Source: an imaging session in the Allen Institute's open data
# A motor cortex neuron that eases off as its water comes within reach

A thirsty mouse had one way to get a drink. A single neuron in its motor cortex had to fire enough to pull a water spout nine steps towards its mouth. One might expect that neuron to work hardest on the last steps. Instead it eased off. By about the sixth step the tongue could touch the still-dry spout, and the mouse began to lick. The neuron then faded, a neighbouring cell grew more active, and the spout often stalled a millimetre or so short of its goal.

The same neuron fell silent during drinking, woke as the next trial began, and carried on through brief pauses in which firing earned nothing. It looks less like a free-standing control knob than like part of an action that the mouse drops once the spout is within reach. That reading rests on 17 cells in one mouse over 25 minutes.

## The circuit and the task

Layer 2/3 of primary motor cortex combines input from sensory cortex and thalamus and passes it to the deeper neurons that command movement. A brain-computer interface gives one of these upper-layer cells an artificial output of its own. In the published version of this task, mice raised the activity of the chosen cell, the conditioned neuron, about twofold within 40 trials, while most surrounding cells changed little (Daie and colleagues, 2026, bioRxiv preprint).

Here a five-month-old female mouse sat head-fixed in a tube. Her cortex carried the red calcium indicator jRGECO1a, which in such mouse lines is found mainly in excitatory pyramidal neurons (Dana and colleagues, 2018, PLoS One). The experimenter picked 17 cells in a field 0.4 mm wide, about 125 micrometres below the surface, and they were imaged 19 times a second. The mouse had also received a virus aimed at the locus coeruleus, the source of cortical noradrenaline, but no signal here can be assigned to those axons.

Each trial began with the spout withdrawing, followed by a tone. A faint glow in the images, probably stray light from the rig, came on with the withdrawal and went out when the trial ended. Whenever the conditioned neuron's fluorescence passed a fixed threshold, it drove the spout forward in steps of 0.68 mm, with a delay of about 0.1 s. Nine steps within ten seconds made water available, and the next lick released it. The mouse succeeded on 90 of 139 trials, taking a median of 6.6 s.

Activity is given below as the percentage rise in fluorescence over a cell's resting level. Rest is the level a cell exceeds four-fifths of the time, so noise alone puts an idle cell at about 8%. Differences are in percentage points, with standard errors.

## Three cells carry most of the activity

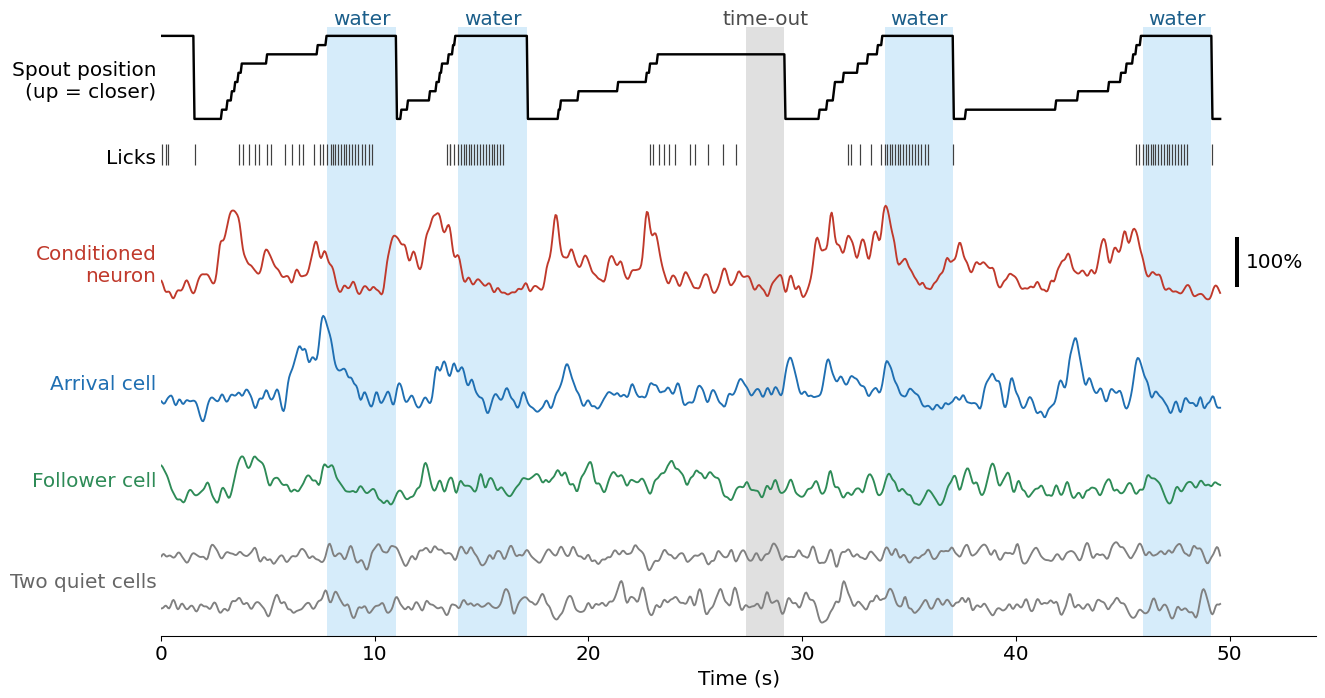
The figure shows five consecutive trials; licks went unrecorded for about a second before each withdrawal. The conditioned neuron worked in bursts, meaning episodes of raised calcium that peaked more than 80% above rest. It produced 284 of them, about 11 a minute. The median burst lasted 1.4 s and peaked at 133%, and within a trial it bought three steps. One burst was seldom enough: 64 of the 90 successes needed two or more. Only 29% of the spout's travel came in the last second before water, whereas most of it did in the published experiments.

Two other cells were busy. One, called here the arrival cell because it favoured the spout's final approach, produced 213 bursts. The other, the follower cell, produced 92. These three cells held 78% of the variation in activity that was not measurement noise. The remaining 14 were quiet, each spending less than 2% of the session in a detectable event.

Both busy neighbours rose and fell with the conditioned neuron, but later, by about 0.4 s. The coupling was loose. Within trials their correlations with it were 0.28 and 0.24, where chance stayed below about 0.08. A lag this long is far too slow for a single synapse. The three cells more probably take part in successive phases of one action, or respond to its consequences, although differences in calcium handling could add to the delay.

The follower cell also reflected the previous outcome. Early in a trial it ran at 26% if the last trial had brought water and at 15% if it had not. That gap remained after allowing for the conditioned neuron's activity and the spout's progress. It could be a short memory of success, or simply a rebound from the silence during drinking described below.

## The conditioned neuron fades as the tongue reaches the spout

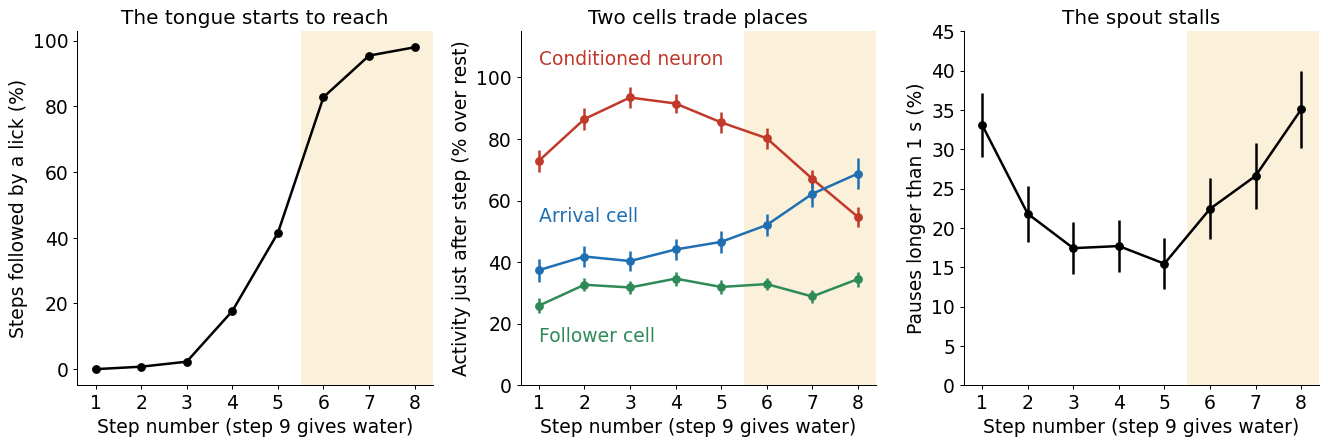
The mouse did not wait for the ninth step. Her tongue touched the spout within 0.4 s of 42% of fifth steps, 83% of sixth steps and nearly all later ones. The shading in the figure marks this zone of dry licking.

The conditioned neuron entered middle and late steps at almost the same level: 106% before steps three to five, and 102% before steps seven and eight. It left them very differently. In the following half second it held 90% after the middle steps but only 61% after the late ones. The arrival cell moved the other way, from 44% to 65%, although part of that rise came before the step or with the water that soon followed. The follower cell hardly cared, at 33% and 31%.

The fading had a cost. The spout paused for more than a second after 17% of middle steps and after 31% of late steps. Of the 49 failed trials, 30 ended only one or two steps short, or 61% against about 40% expected without the late slowing. Pauses were also common after the very first step, which was often triggered by a weaker rise in activity.

A burst that had simply run its course would also fade late in the trial. But with the neuron's previous seven seconds of activity and the elapsed time taken into account, the late-step deficit was still 27 ± 4 points, and it appeared in both halves of the session. Water was not the cause either. A deficit of 18 ± 5 points was present within 0.35 s of the seventh step, when water had arrived in only 4 of 109 cases. The brain shifted by about half a micrometre at late steps, but allowing for this left most of the deficit. Nor did the whole image darken, since the quiet cells brightened by about 3 points.

One clue comes from steps five and six, where the mouse licked promptly on some occasions and not on others. After the same step and the same recent activity, a lick within 0.3 s went with 20 ± 5 points less activity in the conditioned neuron. Licking as such did not hold the neuron down, however. Counting licks as late as half a second all but erased the difference. And when the spout was already parked within reach, a lick was followed by slightly more activity, 5 ± 2 points in the conditioned neuron and 13 ± 3 in the arrival cell.

One possible mechanism is a switch of action. The conditioned neuron may belong to some effort, perhaps of the forelimbs or trunk, that the mouse drops when the spout arrives. The arrival cell may belong to the next phase, or respond to the spout's nearness. Local inhibitory neurons could enforce such a switch, but so could a change in input from elsewhere. No body movements other than licks were available, so this is a guess, and a prompt lick may mark the switch without causing it.

## Drinking silences the busy cells, and a time-out does not

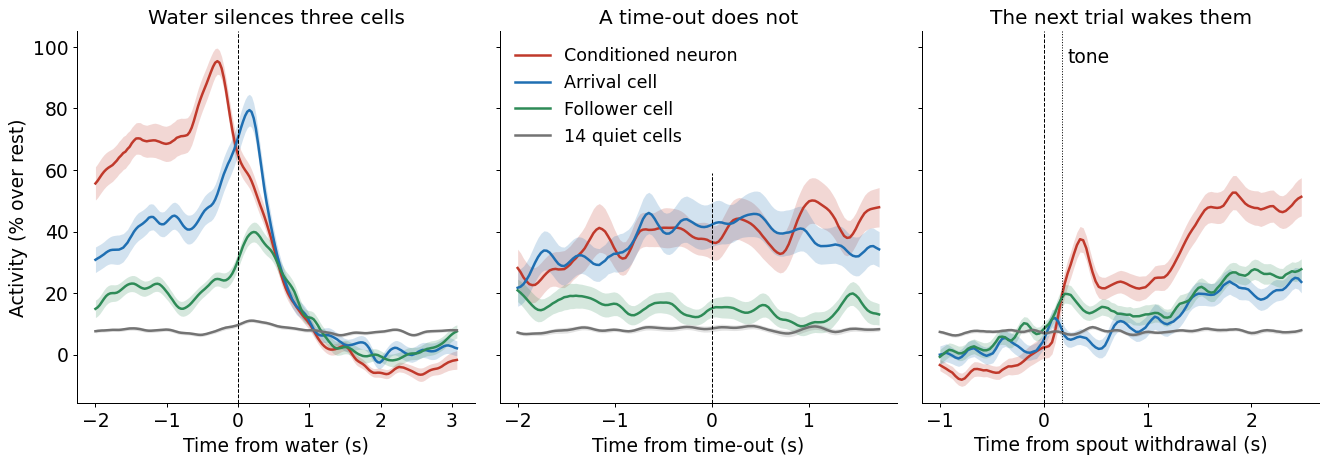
Around a reward the conditioned neuron peaked first, 0.3 s before water, as the task requires. The arrival cell and the follower cell peaked about 0.2 s after water. Then, as the mouse lapped about seven times a second, all three shut down.

Between one and three seconds after water, the conditioned neuron sat at −2%, against 43% during trials. It was lower than in the preceding trial after every one of the 90 rewards, and its bursts fell from 13 a minute to fewer than 2. The arrival cell dropped from 30% to about 2%, and the follower cell from 20% to 2%.

This was more than the usual lull after a burst. After similarly strong activity that moved the spout but brought no water, the conditioned neuron still averaged 39% over the same interval. After bouts of dry licking it averaged 29%. Dry licking therefore went with at most a partial reduction, and drinking with a fall all the way to rest.

A time-out had no such effect. For 1.8 s after a failed trial the spout was frozen and firing was useless, yet the conditioned neuron stayed at 42% and kept bursting about 17 times a minute. No sound announced the time-out, only the end of the faint glow, so the mouse may not have known. The neuron probably follows what the animal is doing, whether or not the interface is listening. It also had a head start after failures: the next trial's first step came 0.5 s after the tone, compared with 1.6 s after a success. The head start did not pay, as 65% of trials succeeded in either case.

The brain shifted by about half a micrometre during drinking. That shift is so closely tied to reward that it can statistically absorb up to half of the conditioned neuron's drop and most of the arrival cell's. It is an unlikely cause, though. A sideways shift five times as large, late in the session, changed the three cells' resting brightness by 8% at most. And during drinking the 14 quiet cells changed by only about 10 points or less, some up and some down. The simplest account is that drinking removes a drive that the three cells share.

## The moving spout may excite the neuron that moves it

The silence ended abruptly, as the right-hand panel above shows. When the spout withdrew after a reward, the conditioned neuron jumped by 35 ± 3 points, rising on 81 of 89 occasions. No other cell rose by more than 10 points. The neuron also responded after failed trials, by 23 ± 7 points, so the response was more than a release from drinking. The rise began about 0.15 s after the spout started to move, and the tone came at 0.18 s. That order favours the spout as the trigger, but the gap is less than one image, so the tone cannot be ruled out. Nor can the glow that came on with the withdrawal.

Forward steps appeared to have a similar, smaller effect. After each of the first four steps, the neuron was 6 to 12 points more active than its own recent history predicted, depending on how the prediction was made. Imitation steps placed at similar moments gave about 3 points. The follower cell gained about 5 points, which may explain part of its lag, while the arrival cell showed no reliable gain. At steps seven and eight the conditioned neuron's gain turned into a loss of 5 to 16 points, again depending on the prediction.

The interface may thus have closed a weak positive feedback loop. On this view the neuron moves the spout, and the sound or feel of the movement excites the neuron, until the spout comes within reach. Motor cortex is known to receive touch input, and in the published apparatus a pole on the spout lets the whiskers track its position. A twitch in reaction to the motor would serve as well. Neither observation settles the matter. The neuron itself caused the forward steps, and each one briefly jolted the image. The withdrawal was imposed from outside, but it never came without the other signs of a new trial.

## Quiet cells have their own rare moments

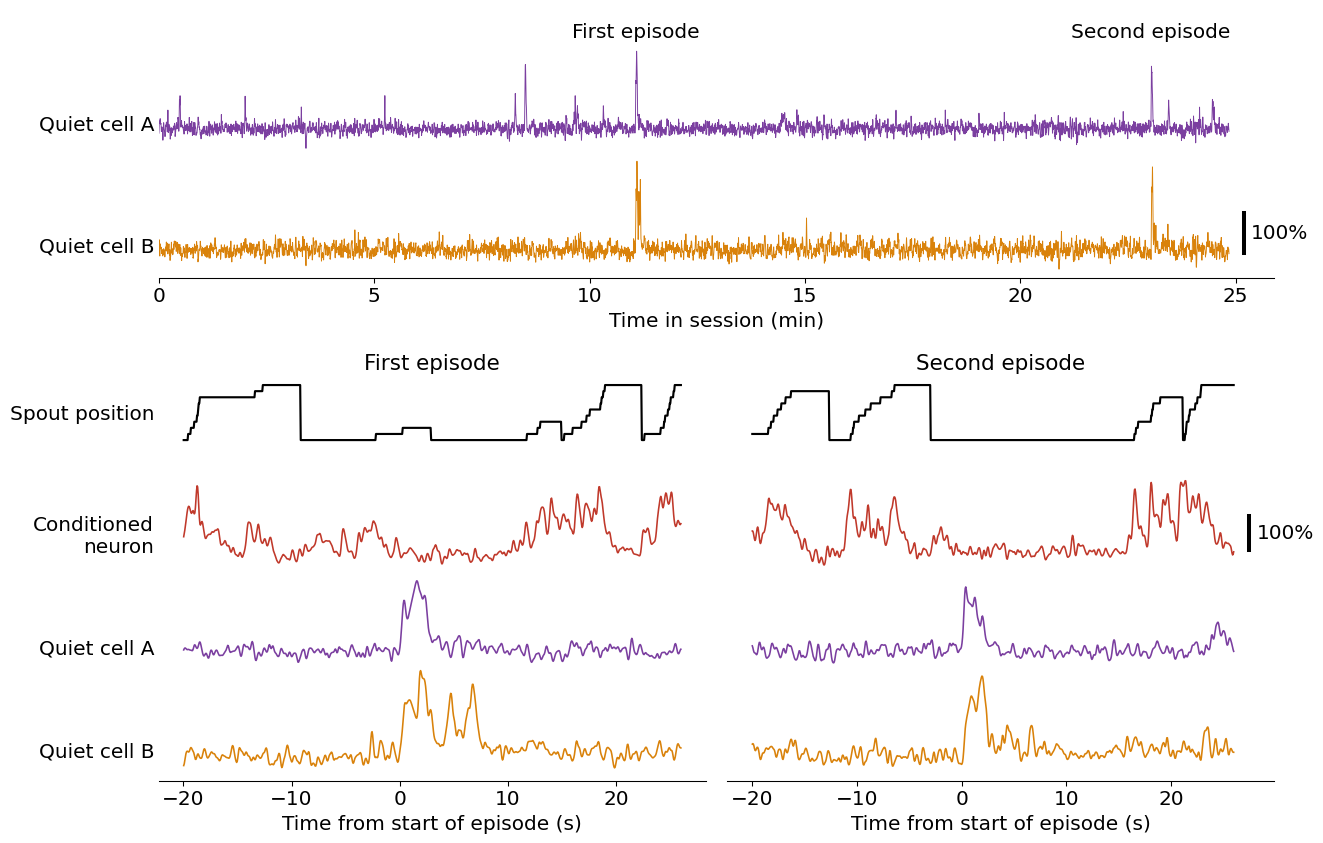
The 14 quiet cells were alive and capable of large signals. Together they produced 127 events that stood well clear of the noise, against only two downward deflections of equal size. Each cell contributed between 2 and 19, on average one every three minutes. The median event reached 76% and lasted a second, and the largest reached 230%, as much as the conditioned neuron's biggest bursts. Single spikes would mostly have been missed, so these events probably represent rare volleys.

The quiet cells mostly acted alone. Twenty-five events fell within a second of an event in another quiet cell, close to the 18 expected by chance. They tended to come when the conditioned neuron was slack. Around those that occurred during trials it averaged 31%, against an expected 42%.

One pair was a striking exception. At 11 minutes, and again at 23 minutes, two quiet cells erupted together, reaching 170 to 230% for about three seconds. These were the two largest episodes of the session for both cells. Each time the conditioned neuron had stopped bursting a few seconds earlier, and it did not burst again for another 12 and 16 s. These were two of its four longest silences, and all four trials they overlapped were lost, although the first was already failing. Without these episodes, the general link between quiet-cell events and a slack conditioned neuron was weaker but still present.

The pair were distinct cells, since each also fired without the other. The follower cell burst within four seconds of each eruption's start, while the conditioned neuron still lay flat, so the cortex had not shut down or drifted out of focus. The brain did shift sideways by about a micrometre each time, which suggests that the mouse moved. A reasonable guess is a bout of grooming or a change of posture, with its own set of neurons and no part for the conditioned one. Two episodes cannot establish this. They do show that a cell which looks idle in a task can be strongly driven on rare occasions.

## The neuron held steady while the task grew harder

This session shows no clear learning. The mouse succeeded on 7 of her first 10 trials and on 80% of the first 40, but on only 59% of the remaining 99. The decline was uneven, with a partial recovery near the end, and chance runs of good and bad trials could have produced it. It came despite the water valve being held open half as long again from trial 44 onward.

The conditioned neuron had not given up. Between the first and last 40 trials, its burst rate during trials went from 13 to 15 a minute and its median burst from 137% to 132%. Its mean activity went from 42% to 46%, with no reliable trend.

Its resting fluorescence, however, dimmed by 13% over the session. The quiet cells dimmed by a similar amount, probably through bleaching or slow optical drift. The threshold stayed fixed, so the neuron needed a rise of 105% to move the spout early on and 127% late. The spout slowed from 1.2 to 1.0 steps a second, a small change beside the scatter between trials. By a rough estimate, undoing the dimming would restore between half and all of the lost speed. Much of what looks like a tiring mouse may have been a fading signal.

The absence of clear learning has a plausible explanation. This neuron was strongly active from the start, and the mouse's existing behaviour already earned water on most trials, leaving little pressure to change. Her earlier training is not documented here, so she may have brought a working strategy with her.

## What this suggests about the circuit

In this small, hand-picked sample, upper-layer motor cortex divided its activity by phase of behaviour. One cell led while the spout was being brought in, another rose as it arrived, both stopped for drinking, and a separate pair fired during two rare interruptions. Wiring one cell to a machine did not free it from that arrangement within 25 minutes.

Two predictions follow. If the conditioned neuron fades because the mouse changes action when the spout comes within reach, keeping the spout away from the tongue until the last step should remove the stall. If the spout's movement feeds the neuron, silently disconnecting the motor on some trials should shorten its bursts.

